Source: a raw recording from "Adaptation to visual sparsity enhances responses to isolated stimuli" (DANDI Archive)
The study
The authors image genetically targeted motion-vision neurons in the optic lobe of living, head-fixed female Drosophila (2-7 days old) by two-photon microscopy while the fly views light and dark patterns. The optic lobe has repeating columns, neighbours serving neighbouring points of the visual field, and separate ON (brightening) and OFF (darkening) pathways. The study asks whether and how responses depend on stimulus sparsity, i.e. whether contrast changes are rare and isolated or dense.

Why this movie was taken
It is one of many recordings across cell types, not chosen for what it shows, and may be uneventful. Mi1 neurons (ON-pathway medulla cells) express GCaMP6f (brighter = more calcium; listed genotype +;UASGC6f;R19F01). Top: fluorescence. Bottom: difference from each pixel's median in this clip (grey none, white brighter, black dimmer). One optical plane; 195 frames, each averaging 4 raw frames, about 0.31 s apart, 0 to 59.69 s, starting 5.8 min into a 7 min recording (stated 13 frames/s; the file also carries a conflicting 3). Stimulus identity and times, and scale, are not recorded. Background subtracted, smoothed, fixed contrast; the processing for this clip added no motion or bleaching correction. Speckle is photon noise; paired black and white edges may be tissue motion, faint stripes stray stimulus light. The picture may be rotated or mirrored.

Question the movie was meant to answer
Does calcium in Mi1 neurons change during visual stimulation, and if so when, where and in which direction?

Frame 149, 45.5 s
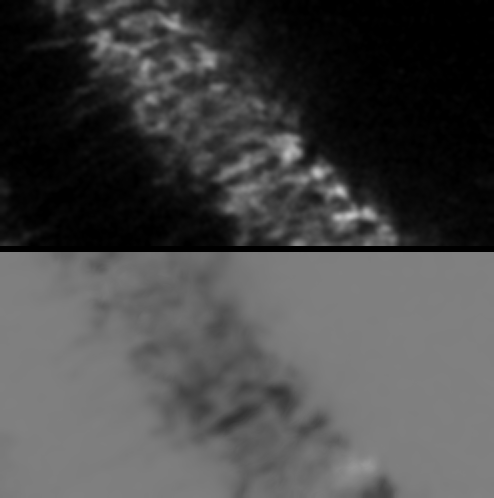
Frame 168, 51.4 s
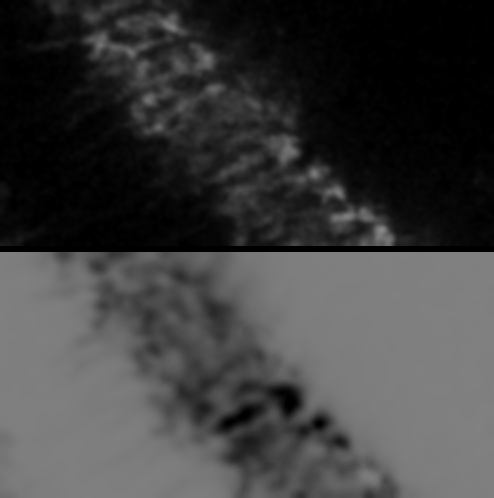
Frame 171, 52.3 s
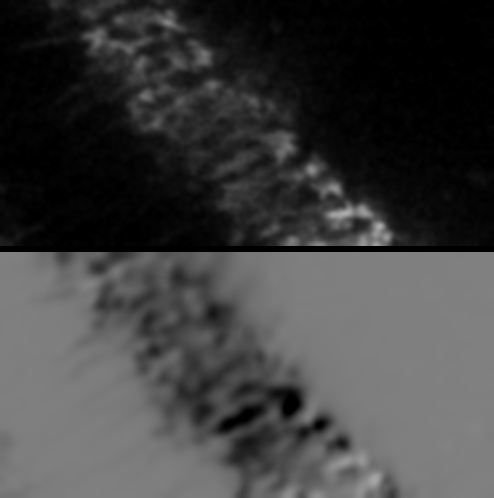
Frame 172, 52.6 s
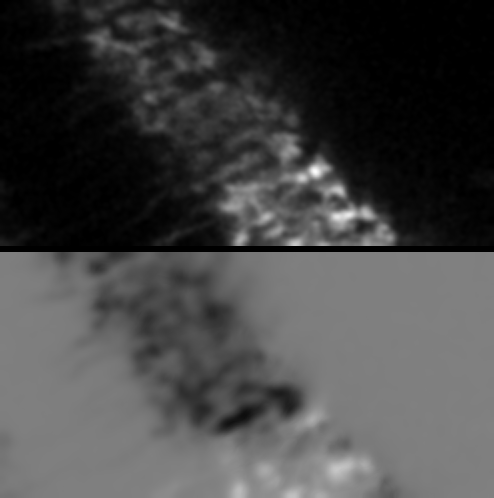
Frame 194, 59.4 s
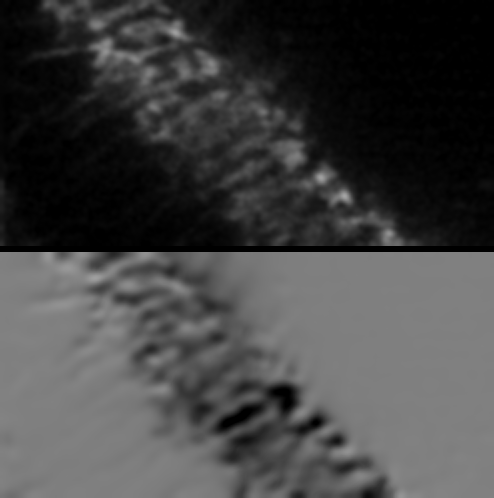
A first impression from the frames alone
Two Mi1 calcium waves cross the same columns in opposite directions about 5 s apart. Seen: the far end leads at 47.1 s, the middle follows at 47.4 s and the block beside the terminal cluster at 47.7 s. At 52.3 to 53.2 s the order is reversed, and earlier columns decay while later ones rise. Known: neighbouring columns view neighbouring points, and light disinhibits Mi1. Inference: a bright edge or bar moved one way and then back. A fixed delay between columns cannot reverse its order. Because stimulus times are missing, activity spreading within the circuit without a moving stimulus remains possible but less likely. The apparent durations (about 0.6 and 0.9 s) differ by only about one averaged frame, so a speed difference is not established.

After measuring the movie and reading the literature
Brightening sweeps along fly visual columns, then back
In one fly's brain, calcium brightening crosses a row of light-responsive Mi1 cells in one direction and about five seconds later crosses the same row the other way, probably because bright patterns swept across the fly's view both ways, although no stimulus record exists to prove it.

First, what could not be tested. The claim that a moving pattern caused these waves needs the stimulus log, which does not exist for this file, and onset times in the unaveraged raw frames, which I did not have. The source paper could not be found. The cause is therefore inferred.

What is seen is solid. Mi1 cells repeat once per medulla column, and neighbouring columns view neighbouring points. In frame-difference maps the first wave runs from the far tip (frame 154) through the middle (155) to the lower-right block (156); the second runs from the lower-right corner (171) back to the tip (174). Of 106 tiles, 68 respond in both events. Of 985 distant tile pairs, 964 reverse their order between events and none keep it. The result holds in both axial halves, with and without registration, and for separate onset estimators. The weakest part is the far tip in event 1, a 5-10% rise.

Could processing have produced it? Averaging 4 raw frames blurs onsets by up to 0.31 s and limits speed estimates, but it treats all columns alike and cannot reverse an order; the raster adds under 0.08 s in one direction (inference). Smoothing is spatial. The median-difference panel was not used for timing. Measured image shifts alone change segments by at most 8%, although the shift reaches 5.2 px at frame 171. The clip is one minute of seven, so two sweeps say nothing about how often they occur.

Repetition is partial. One rule that finds both main sweeps finds one sweep in each of the two other Mi1 flies, 2 of 15 events; no opposite-order pair passes, though one fly comes close (frames 28 and 178). Tm3 and Tm2 were not testable by that rule. Those two Mi1 flies share event timing slightly beyond shifted controls (0.33 against 0.317), modest evidence for a stimulus program in those recordings.

The best reading is a bright feature moving one way and then back, about 88%. Edge and bar are not separable, since Mi1's light response is itself transient. Circuit-generated waves and sequentially lit stationary patches remain possible. A speed difference is not established.

This kind of wave is known: T3 columnar neurons show a retinotopic wave as a bar sweeps, shown for both bar directions (PMC10115446). What is left is only that it is visible in Mi1 in this fly, as expected from Mi1's receptive field. Low score.

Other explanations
1) Activity spreading inside the circuit without a moving stimulus: about 6%. For: no stimulus log. Against: order reverses within 5 s, and Mi1 events elsewhere include nearly simultaneous ones along the band (0.05 s at frames 34-38 of rec_16123707). Not excluded.
2) Two different stationary stimuli (for example patches lit in sequence, or an expanding pattern) rather than one moving feature: about 4%. Not separable at 0.31 s per frame.
3) Tissue motion or focus change: about 1%. In-plane at most 8%; axial motion could not be measured.
4) Raster-scan timing: under 1%; at most 0.08 s and one fixed direction (inference).
5) Fixed column delay to full-field flashes: under 1%; 0 of 985 pairs keep the same order.
6) Stray stimulus light: under 1%; background flat.

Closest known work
Nearest: PMC10115446 (opened in passages): T3 columnar dendrites in medulla layer 9 show 'a robust retinotopic wave of activation as the bar swept across the retina', with front-to-back and back-to-front bars. Same: columnar calcium sweep following a moving object. Differs: T3 not Mi1, stimulus known.
PMC13211874 (opened in passages): GCaMP6f in Mi1, transient then plateau to light, spatial receptive fields; no column-to-column sweep in those passages.
PMC10673857 (passages): Mi1 responses to expanding UV discs; no sweep in those passages.
PMC6823504 (passages): Mi1 voltage and glutamate imaging, full-field flicker.
PMC8371135 (passages): Tm9 receptive fields from bars.
Left as new: only that the same kind of wave is seen in Mi1 here, which is expected from its known receptive field.

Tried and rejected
Against or inconclusive: (a) the first sweep detector missed both main-movie sweeps; replaced by one that finds them. (b) Under the replacement, 13 of 15 events in the other two Mi1 flies are not sweeps, and no opposite-order pair passes. (c) rec_16123707 frame 182 and rec_16123726 frame 22 change value with window, so neither is used. (d) Candidate third sweeps at 139-144 and 193-195: no consistent order (rho -0.48, -0.47). (e) Main-movie timing against rec_16123726: best r 0.24 at an arbitrary shift, uninformative. (f) Speed difference: centroid lags differ (0.43-0.46 against 0.65 s) and an idealised simulation says this is resolvable, but the kernel fit disagrees on event 1, so not claimed. (g) Far end leads event 1 by only a 5-10% rise. (h) Registration shift reaches 5.2 px at frame 171.

